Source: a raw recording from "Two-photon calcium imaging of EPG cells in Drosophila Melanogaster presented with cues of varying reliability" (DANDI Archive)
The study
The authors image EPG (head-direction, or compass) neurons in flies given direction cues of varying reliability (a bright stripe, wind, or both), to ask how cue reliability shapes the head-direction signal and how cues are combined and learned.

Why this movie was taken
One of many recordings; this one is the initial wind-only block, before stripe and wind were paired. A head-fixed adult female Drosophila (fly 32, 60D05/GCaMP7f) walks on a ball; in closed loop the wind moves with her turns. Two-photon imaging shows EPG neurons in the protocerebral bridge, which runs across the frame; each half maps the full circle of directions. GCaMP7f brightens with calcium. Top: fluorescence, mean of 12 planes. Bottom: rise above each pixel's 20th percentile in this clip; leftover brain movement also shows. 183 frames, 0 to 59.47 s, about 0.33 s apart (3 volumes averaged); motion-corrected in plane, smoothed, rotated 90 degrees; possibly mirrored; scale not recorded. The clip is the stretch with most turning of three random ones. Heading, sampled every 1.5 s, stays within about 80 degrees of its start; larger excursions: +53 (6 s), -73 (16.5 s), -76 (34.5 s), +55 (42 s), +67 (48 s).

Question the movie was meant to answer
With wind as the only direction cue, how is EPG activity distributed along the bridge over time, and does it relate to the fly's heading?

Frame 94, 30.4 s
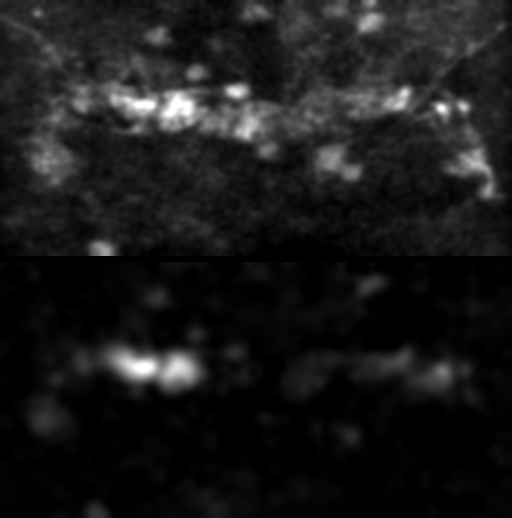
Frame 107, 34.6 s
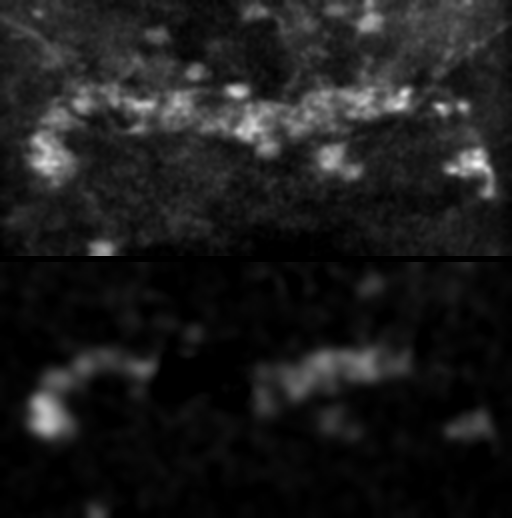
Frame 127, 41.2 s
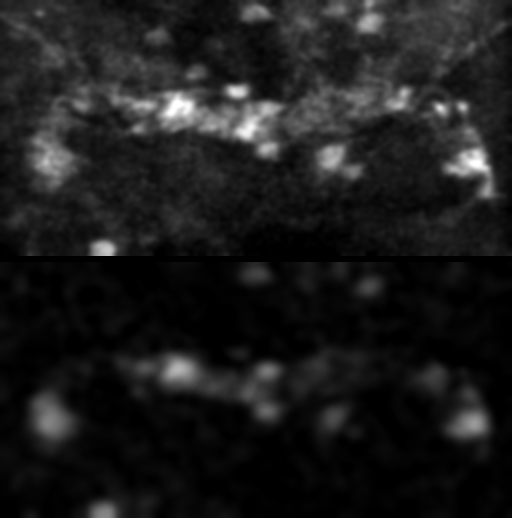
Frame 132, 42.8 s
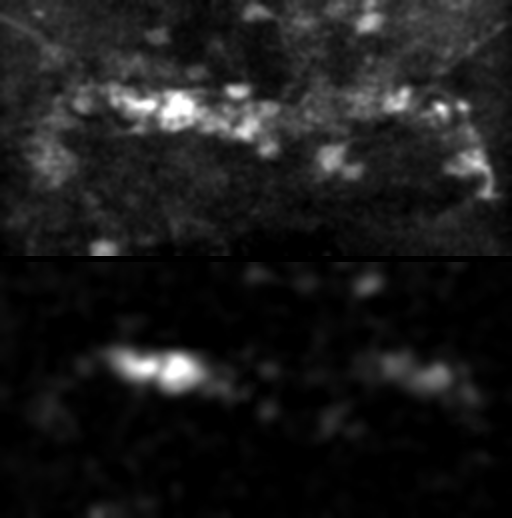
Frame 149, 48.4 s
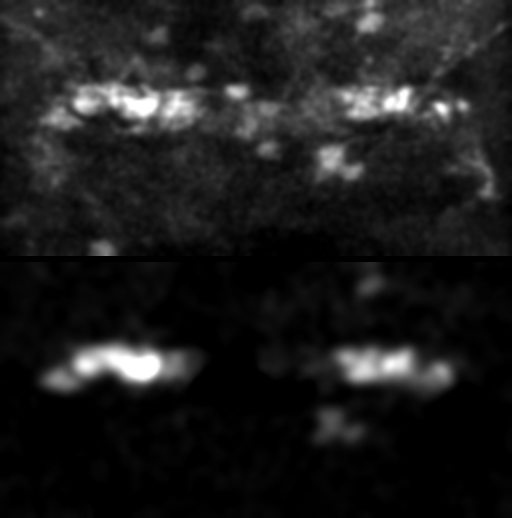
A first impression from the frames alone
The compass overshoots one turn, mostly ignores the return turn, then makes up the difference during a later, smaller turn. Frames and listed headings: the bump sweeps about two thirds of the map forward for a listed turn of 85 degrees, takes back only a small part of an equal return turn, and at 41.2-41.8 s goes back about 200 degrees for a 42 degree turn. The two errors largely cancel. Inference: cancellation is expected if a slow reference (wind or a learned map) keeps pulling the bump and a turn releases it. Chance slips of pure path integration need not cancel. One event cannot decide, and heading at 1.5 s intervals may miss turns.

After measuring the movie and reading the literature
Fly compass slips, then returns, in wind
In one fly with only wind to steer by, the brain's compass signal once jumped much further than the recorded turn and came back over about ten seconds; why it came back is untested, and turning was not shown to be what released it.

EPG neurons hold a bump of activity that should rotate opposite to the fly. The claim is that with wind alone the bump overshot one turn, mostly ignored the return turn, and later made up the difference in a smaller turn, hinting at a slow reference that turns release. This is one event in 1 of 6 movies opened, and the decisive data (full-rate heading, wind-motor position, air off) are not in these files.

The slip is real. Seven of seven decoders move the bump forward 212-270 deg between 33.7 and 35.0 s, for a listed 85 deg turn, in both halves and without in-plane motion. The same code follows this fly well when a stripe is added (accuracy 0.90). Heading is nearly the same before and after, yet the bump stays displaced by 139-262 deg for several seconds, so the lasting shift does not rest on coarse heading samples, although the peak overshoot may. Averaging planes and volumes could blur a jump but would not produce this shift.

The return turn took back little: gain below 0.75 in 14 of 14 variants. The final '200 deg for 42 deg' is weaker. It is 102-186 deg by decoder, exceeds gain 1.8 in 8 of 14 variants, and belongs to a return that starts near 38.2 s and lasts about 10 s. Some frames there have poor fits. Net, 13-48 deg is left over.

Is the cancellation meaningful? Two results disagree. From the peak, random steps return this fast in at most 5.5% of runs in every variant, which favours a restoring pull, but the event was chosen because it cancelled. Over the whole clip, mean reversion is not significant (p 0.13-0.19), while a variance-ratio test detects anchoring in the stripe-plus-wind control (0.24, p=0.03). I cannot separate chance wandering from a weak pull.

Release by turning has no support. Outside the slip, larger turns do not bring larger restoring steps (p 0.24-0.52), and a similar pair of turns at 15-18 s showed no overshoot. A rival turns the story round: offset had drifted about 150 deg from 12 to 33 s, and the slip restored it. Fly 40's three slips are ramp-then-jump, but dim and of uncertain direction.

The nearest paper opened, PMC5440168, describes bump drift and larger slow shifts in darkness; PMC10060160 shows offset drawn back to baseline in mice. The source paper treats such wandering as encoding accuracy. I judge this compass slippage under a weak cue, with one unreplicated fast return.

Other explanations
(a) First reader's reading, a slow reference released by a turn: about 7%. For: net cancellation (13-48 deg, 7 of 7 decoders); large gain at the 42 deg turn in 8 of 14 variants. Against: the return starts near 38.2 s and spans about 10 s. Outside the slip, larger turns do not bring larger restoring steps (r -0.01 to 0.12, p 0.24-0.52, 14 variants). A similar pair of turns at 15-18 s (-60, +79 deg) showed no overshoot (gains 0.43-1.39 and 0.52-1.10).

(b) The slip is the correction and the drift is the error: about 13%. For: offset fell from +25 at 12 s to about -125 at 33 s, and the slip put it back near its 10-18 s value before it fell again. Fly 40 jumps three times from offsets near 340 to about 110-190 deg. Against: one cycle in fly 32; in fly 40 the vector is short and jump direction uncertain. Which offset is 'right' is unknown.

(c) Undersampled heading or wind-motor lag: about 7% for the whole effect, more for the peak overshoot. A 120 deg wind shift takes about 0.4 s. Matching heading before and after rules out undersampling for the lasting shift only if hidden turns are tracked at gain 1.

(d) Decoder, baseline, projection or motion artefact: about 3% for the forward slip (7 of 7 decoders, both halves). For '200 deg in one turn' it is a serious concern (102-186 deg).

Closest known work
NEAREST: PMC5440168 (Turner-Evans 2017; opened in part). EPG bump tracks turns in darkness with drift and 'larger, low frequency shifts', and makes large movements during small turns when P-EN output is blocked. Same kind of wandering; differs in darkness or genetic block, no wind, no return described in the passages read. Left as new here: one return within about 10 s in wind, unreplicated.
PMC10060160 (Ajabi 2023, mouse; opened in part): offset drifts in the dark and is drawn back to a baseline after a brief imposed cue shift. Closest to the pull-back; differs in species, imposed shifts, tens of events.
PMC12321575 (source; opened in part): same flies and rig, offset variability as a vector strength; no event-level analysis found.
PMC13450861 (opened in part): spiking model with noisy drift and landmark reset.
PMC9286743 (seen in search only): model of learned path-integration gain.
PMC4704792 and PMC8115876 could not be opened.

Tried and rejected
In-plane motion: at most 0.2 px. Decoder artefact for the slip: rejected, 7 of 7. My earlier statement that the return is no better than chance: withdrawn, because it rested on a 150 deg slip; from the measured peak, chance gives at most 5.5%, though post hoc. My earlier '140-200 deg away' and 'drift as large as the event': corrected to 139-262 deg and about 120 deg. Turn release: not supported. Whole-clip mean reversion: not significant. Von Mises fit to 10th-percentile dF/F has a whole-cycle ambiguity (range about 485 deg). Searches for self-cancelling slips or mean-reverting EPG offset found no direct report.

